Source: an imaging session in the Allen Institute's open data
# Somatostatin cells in a patch of visual cortex barely respond to two familiar pictures, and movement amplifies their response to most of the rest

This mouse had seen the same eight photographs in 14 earlier sessions. Six of them set off a wave of activity in the somatostatin-expressing (Sst) inhibitory neurons of one patch of its primary visual cortex. The other two left most of those neurons almost silent, although the mouse reported 10 of 12 changes to one of the two. When a picture did drive the cells, the size of the wave depended on what the animal was doing. Running more than doubled it, and at rest even a brief, unrewarded bout of licking was followed by a response 1.7 times as large. Whether the picture had just changed, which was the only thing the mouse was paid to notice, made almost no difference to the population.

## The cells and the experiment

Other work has shown that Sst cells in the upper cortical layers collect excitation from pyramidal neurons over a wide area and return inhibition to pyramidal dendrites. They respond best to large stimuli (Adesnik et al., 2012) and to high contrast, and they are locked in mutual inhibition with VIP interneurons, which prefer weak stimuli (Millman et al., 2020). Their activity therefore indicates when a patch of cortex is applying one of its main brakes.

Here 35 labelled cells, a few possibly processes rather than cell bodies, were followed by two-photon imaging of the calcium indicator GCaMP6f, at nominal depths of 75, 150 and 225 µm, in a four-month-old male mouse. For an hour, a picture flashed for 250 ms every 750 ms. It repeated for a median of 26 seconds and was then replaced by another, and licking just after the change earned water. A few flashes, 158 in all, were omitted. Five minutes of grey screen came before and after the task, and a 30-second film was shown ten times at the end.

The mouse was impatient. It began a bout of licking about every three seconds and spoiled 1,017 of 1,132 trials by licking early. It was nonetheless watching, and reported 65 of 97 changes; 20 of its 32 misses came in a single mid-session lapse of under five minutes. After a wait of three to six seconds since its last lick, it licked at 84% of changes and 37% of repeats.

Flashes excited 27 of the 35 cells, nine at each depth, and suppressed four. The remaining four had no clear overall response. The excited cells, called the driven cells below, began to brighten about 70 ms after picture onset, were halfway up at 120 ms and peaked near 250 ms. A "response" is the rise in fluorescence 150 to 350 ms after onset, often given as a percentage of the cell's average response to its best picture. Ranges in brackets are 95% confidence intervals. All measurements come from this one session.

## The driven cells share a blind spot

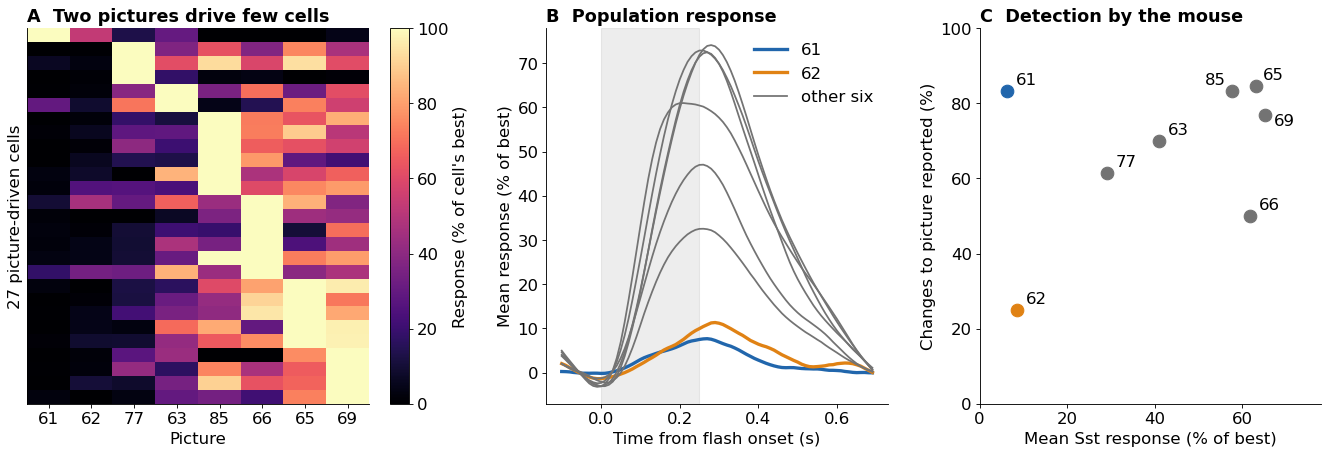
Pictures are named by their catalogue numbers. Pictures 61 and 62 evoked on average only 6% and 9% of each cell's best response, whereas the six effective pictures evoked 29% to 65% (panels A and B; shading marks the flash). In 22 of the 27 cells, the two weak pictures gave less than a tenth of the response to the other six. Only one cell preferred picture 61, and none preferred 62.

The gap appeared at all three depths, in separate halves of the presentations, and during both rest and running, although running lifted picture 62 to about 20% of best, mostly through a few cells. It also appeared in the mesh of Sst processes between the cell bodies, apart from a small region of the shallowest plane that responded to picture 62, so it is unlikely to reflect which cells happened to be picked out. Nor were the cells merely reflecting the glow of that mesh, since their own signals were typically five times larger.

Beyond this shared blind spot, the cells went their own ways. A cell's profile across the eight pictures matched its own profile on separate presentations with a median correlation of 0.84, and another cell's with a correlation of 0.38. With the two weak pictures left out, a cell still agreed with itself (0.68), but agreement between cells almost vanished (0.04). Each effective picture was the favourite of two to six cells. A single flash's pattern across all 35 cells identified the picture 70% of the time in held-out presentations, against a chance level of 12.5%.

The likely explanation has two parts. Neighbouring Sst cells pool excitation from roughly the same region of the visual field, so a picture that offers little contrast there fails all of them together. Once the region is driven, each cell's particular sample of pyramidal inputs sets its preference. The pictures themselves were not available for inspection, so low local contrast remains a guess.

## The mouse can report a picture that these cells barely register

The mouse reported 10 of 12 changes to picture 61, about as many as for the pictures that drove Sst cells hardest (panel C). It reported only 3 of 12 changes to picture 62, no better than guessing. Picture 61 also produced one of the largest flash-locked swings in pupil size, and picture 62 the smallest. Across all eight pictures, Sst response and detection were not reliably related (rank correlation 0.29), though eight points make a weak test.

Picture 62 may simply be a faint stimulus for this animal. Picture 61 plainly is not, so a strong Sst response in this patch is neither required for detection nor an automatic result of familiarity. Familiar stimuli are known to recruit Sst cells more than novel ones do (Hayden et al., 2021), but here two pictures from the same well-learned set could differ tenfold. Presumably the mouse detects picture 61 through other parts of the visual map, or through local excitatory cells, which were not recorded.

## Running amplifies visual responses without exciting the cells itself

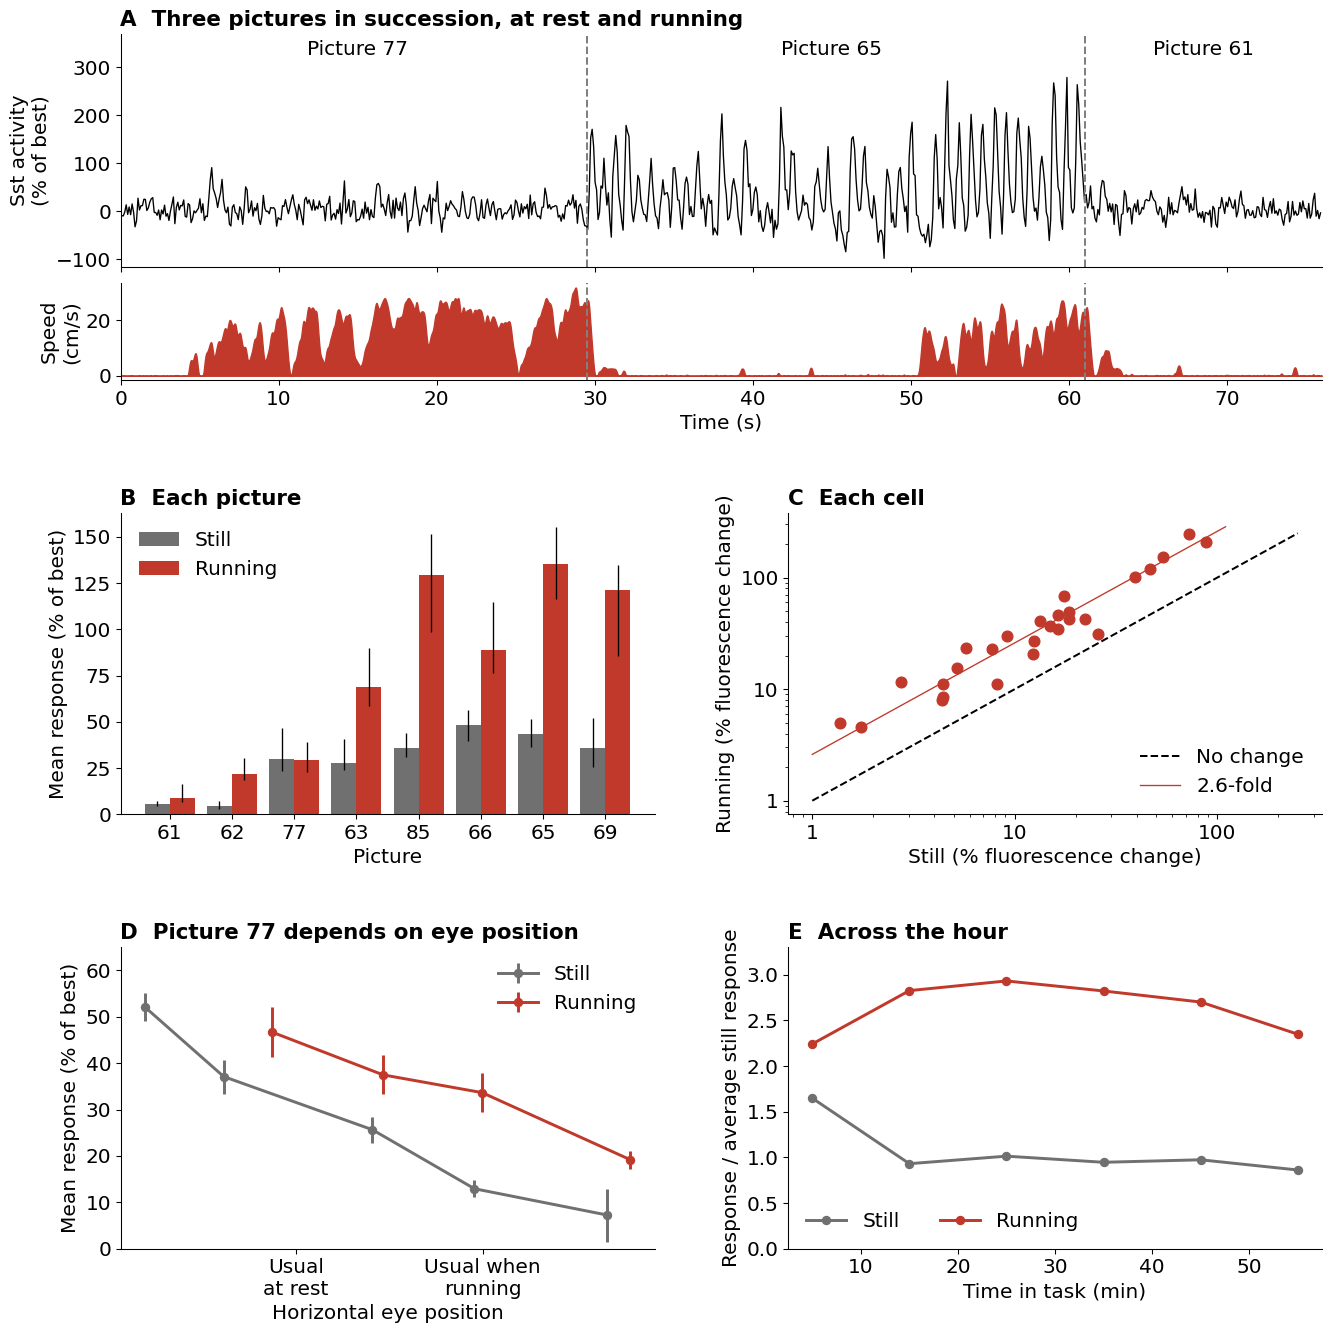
The mouse ran faster than 5 cm/s during 24% of flashes. Running enlarged the response of the median driven cell 2.6-fold (2.2 to 3.0). All 27 cells shifted upward, by factors from 1.2 to 4.3, and the increase was individually reliable in 25. Strong and weak responders were scaled by similar factors (panel C), as were the three depths.

Most of the effect arrived at a walk. Relative to rest, responses to effective pictures were about 1.8 times as large at 1 to 5 cm/s, 2.2 times at 5 to 10 cm/s, and 2.5 to 2.6 times at all higher speeds. Across 20 starts from rest, the response had reached 1.7 times its resting size as the wheel began to turn, and 2.5 times by the next flash.

Without a picture, running did nothing detectable. The driven cells stayed silent through 41 omitted flashes during running, and they did not brighten during the 25 seconds of running on the grey screen.

Pupil-linked arousal explained only part of the gain. At matched pupil sizes, running responses were still 2.5 times resting ones. Within a series of repeats, a wider pupil did go with a larger response, but allowing for pupil, gaze, licking and brain movement together left a running gain of 1.9 (1.6 to 2.4). The gain was just as large on flashes when the brain barely moved.

One picture seemed to break the rule. At rest, pictures 63 and 77 drove the population equally, at about 30% of best. Running multiplied the response to picture 63 by 2.4 and the response to picture 77 by 1.0 (0.7 to 1.2). The four strongest pictures gained 1.8-fold to 3.6-fold (panels A and B).

The eye accounts for much of this exception. It shifted sideways during running, and the response to picture 77 depended steeply on where it pointed. Even at rest, that response fell from 52% of best with the eye turned the other way to 13% with the eye in its usual running position (panel D). At matched eye positions, running enlarged it 1.8-fold (1.1 to 2.9), though by less within single series of repeats, while the gain across pictures stayed at 2.5. The shift probably slides an effective part of picture 77 out of the region these cells watch.

These results agree with reports that locomotion raises Sst activity during visual stimulation but hardly at all in darkness (Pakan et al., 2016), and that the increase depends on stimulus size (Dipoppa et al., 2018). They do not fit the simplest disinhibition scheme, in which running recruits VIP cells that shut Sst cells down. More probably, running strengthens the visual responses of the pyramidal cells that feed the Sst cells. The enlarged response began at about the same time but grew for longer, reaching half height at about 135 ms rather than 105 ms.

## The cells do not foretell a lick, but they respond more after one

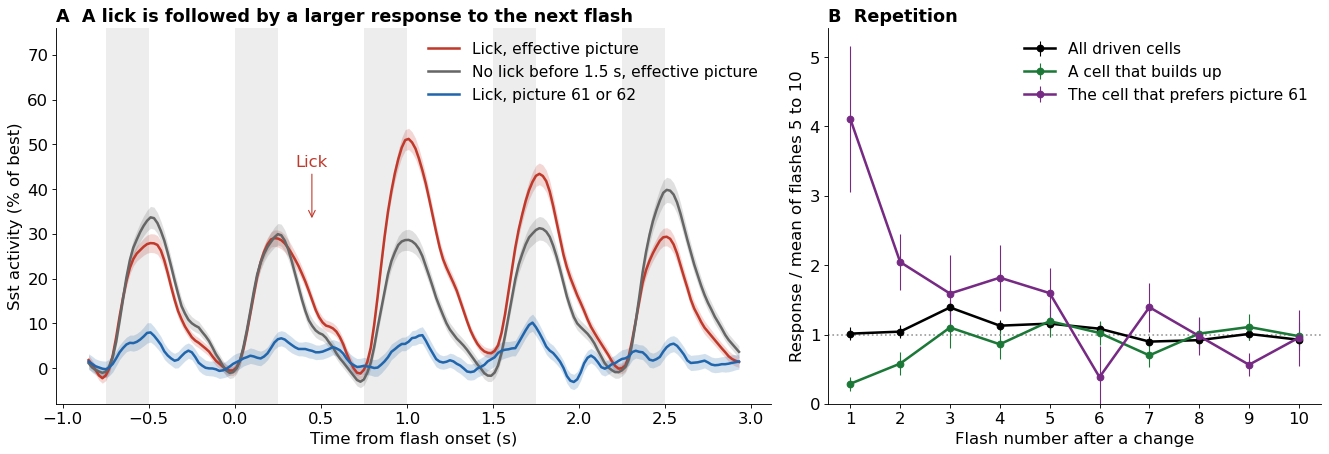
The mouse's many premature licks allow the same picture to be compared with and without an action, and with no reward. In the resting mouse, the response to a flash that drew a lick was no different from the response to one that did not: 9% larger, with a range from 18% smaller to 38% larger. The early pattern across cells predicted the lick no better than shuffled data did (a score of 0.54, where 0.5 is chance). On real changes, responses were larger before hits than before misses by 13% of best, but outside the mouse's lapse this shrank to an unreliable 5%.

The clear effect came afterwards (panel A; grey bars mark flashes). Following 230 unrewarded lick bouts, the response to the next flash was 1.7 times (1.4 to 2.0) the response to the flash before the lick. It rose in 25 of the 27 cells, reliably in 16. One flash later the factor was 1.3, and by the third flash, about two seconds after the lick, the boost had gone. Without a lick, successive responses were nearly equal (1.07).

Like running, licking amplified a visual response without creating one. The extra activity waited for the next picture, and licks during pictures 61 and 62 produced no comparable wave. The boost survived when the wheel did not twitch (1.6) and when the gaze did not shift (1.7). During running, licks added nothing (0.94).

Licking does move the brain, and the boost grew with that movement, from an uncertain 1.1 in the stillest third of cases to 2.1 in the third that moved most. A mechanical contribution cannot be excluded, but it would not easily explain why the boost needs an effective picture. A reasonable guess is that vigorous licking briefly engages the same modulatory system as running, perhaps acetylcholine release, and that running has already saturated it. If so, this mouse's "rest" was a state whose visual gain jumped and decayed every few seconds.

## Neither a new picture nor long repetition alters the summed response much

The population did not mark the change of picture. Across 78 changes to an effective picture, the first flash evoked 1.02 times (0.85 to 1.19) the response to flashes five to ten (panel B above). A bump on the third flash may reflect the drinking that followed most changes. The response after an omitted flash was also unchanged (0.99).

This flat average concealed opposite behaviours. Five cells responded reliably less to the first flash than to later ones, and three responded more. One of the five began at 29% of its later level and needed three flashes to reach it. In contrast, the lone cell that preferred picture 61 responded about four times as strongly to that picture's first appearance as to later ones, though this rests on only 12 changes. Both sensitizing and depressing Sst cells have been described in this area (Heintz et al., 2022). Excitatory synapses onto Sst cells typically strengthen with use, which may offset the fading of their pyramidal inputs.

At rest, responses after 40 or more repeats were 22% (2% to 38%) smaller than responses early in the same series. Most long series began with a reward, however, and relative to flashes 11 to 20 the late responses were unchanged (1.0; 0.8 to 1.25). The fall may therefore be the after-effect of drinking rather than adaptation. During running there was no decline (a ratio of 1.10, in ten series).

Across the hour, the only clear drop came at the start (panel E of the running figure). Resting responses were 1.6 times their session average in the first ten minutes, chiefly the first three, and then held at about 0.9 to 1.0. Running responses stayed between 2.2 and 2.9 on the same scale, so the cells kept their capacity to respond. Fading alertness is an unlikely cause: the resting pupil was 16% wider in the last ten minutes than in the first, and the mouse reported 19 of its last 23 changes. The early drop may instead be quick habituation.

## Four cells work in the gaps between pictures

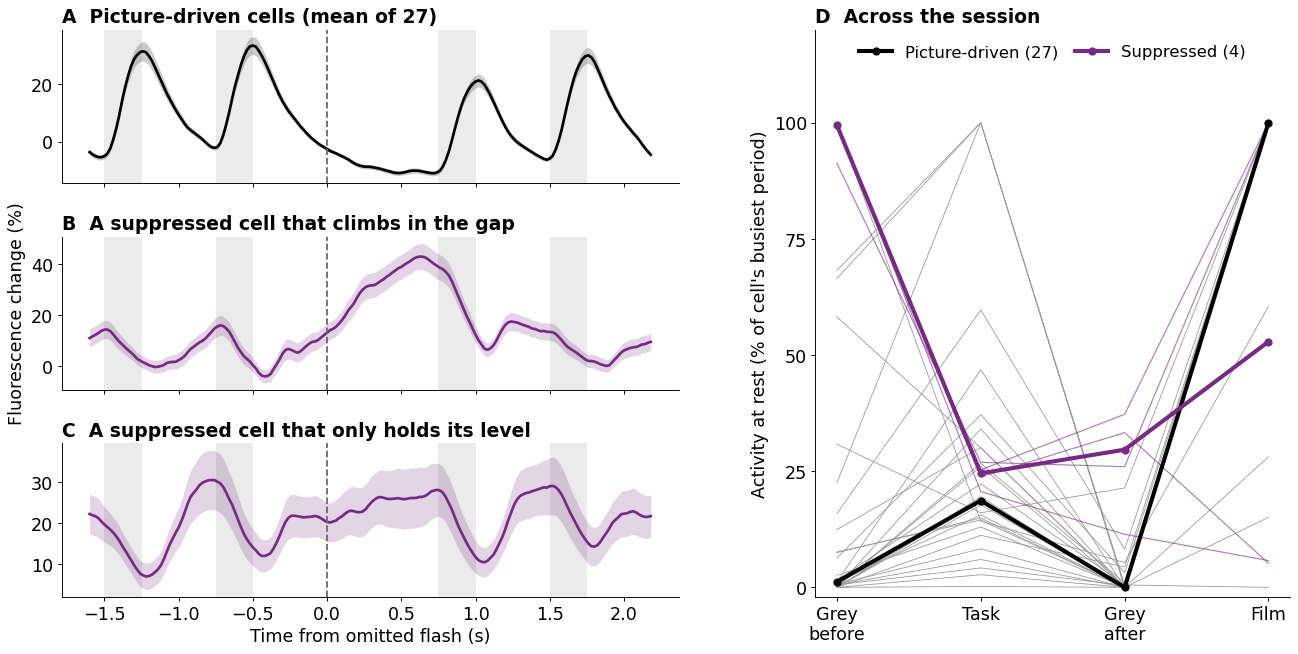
The driven cells depended almost entirely on visual input. On the grey screen their firing, as inferred from calcium transients, fell to about a tenth of its task level, and none responded to an omitted flash (panel A).

The four suppressed cells, three of them in the shallowest plane, did the opposite. They were active between flashes, and the average flash cut their inferred firing by about 90%. The dips were present in their raw fluorescence, so they did not arise from correcting for background glow.

When a flash was omitted, two of the four kept climbing until the next picture cut them off (panel B), one held its level (panel C) and one declined. The climb was already under way before the missing flash was due, like the ramps seen in electrical recordings in the same task (Nitzan and Buzsáki, 2025), which suggests continued release from inhibition. But the two cells then fired at two to three times their rate in an ordinary gap, so a response to the omission itself remains possible.

The driven Sst cells are an obvious candidate for the source of that inhibition, but they are unlikely to be the only one. Pictures 61 and 62, which scarcely engaged them, still cut the firing of the suppressed cells by about 60% to 80%.

The suppressed cells also distinguished two identical grey screens (panel D). Before the task they were 3.4 to 4.9 times as active as during it. After the task they were only 0.6 to 1.5 times as active. Two became highly active again during the film, so they at least had not been lost from view. Thirst or anticipation might sustain the early activity, but one session cannot separate these from the mere passage of time.

The identity of these four is open. Sst cells comprise several molecular subtypes, and inhibitory subtypes differ in how they follow brain state (Bugeon et al., 2022). This mouse line also labels a few percent of non-Sst cells (Hu et al., 2013).

## A film keeps the same cells busier than the task does

With the mouse at rest, 24 of the 27 driven cells were more active during the film than during the task. The median cell's fluorescence above baseline roughly doubled, and its inferred firing, which misses weak activity, rose fivefold. Twenty-five followed the film reproducibly from one showing to the next. At its preferred moment, the median cell reached roughly three times its response to its best picture. Even one of the flash-suppressed cells responded strongly and punctually to a few scenes, so its suppression did not extend to vision in general.

Much of the film's advantage is probably duration. Averaged over the whole film, the median cell's inferred firing was only about 0.6 of the rate it reached during a flash of its best picture. Flashes recruit these cells briskly and then release them, whereas a continuous scene keeps recruiting them and lets calcium accumulate.

## What this suggests about the circuit

In this mouse, picture content determined whether most Sst cells responded, and recent movement largely determined how much, as if they gauged how strongly their patch of cortex was being driven. Changes, omissions and impending licks left little trace in their summed activity. If their calcium signals translate into transmitter release, the dendrites of nearby pyramidal cells receive their strongest Sst inhibition when the animal moves through a scene that suits the patch, and very little during a picture that it readily reports. That would be a useful way to keep amplified excitation in check, but testing it would require recording the excitatory cells or silencing the Sst cells.

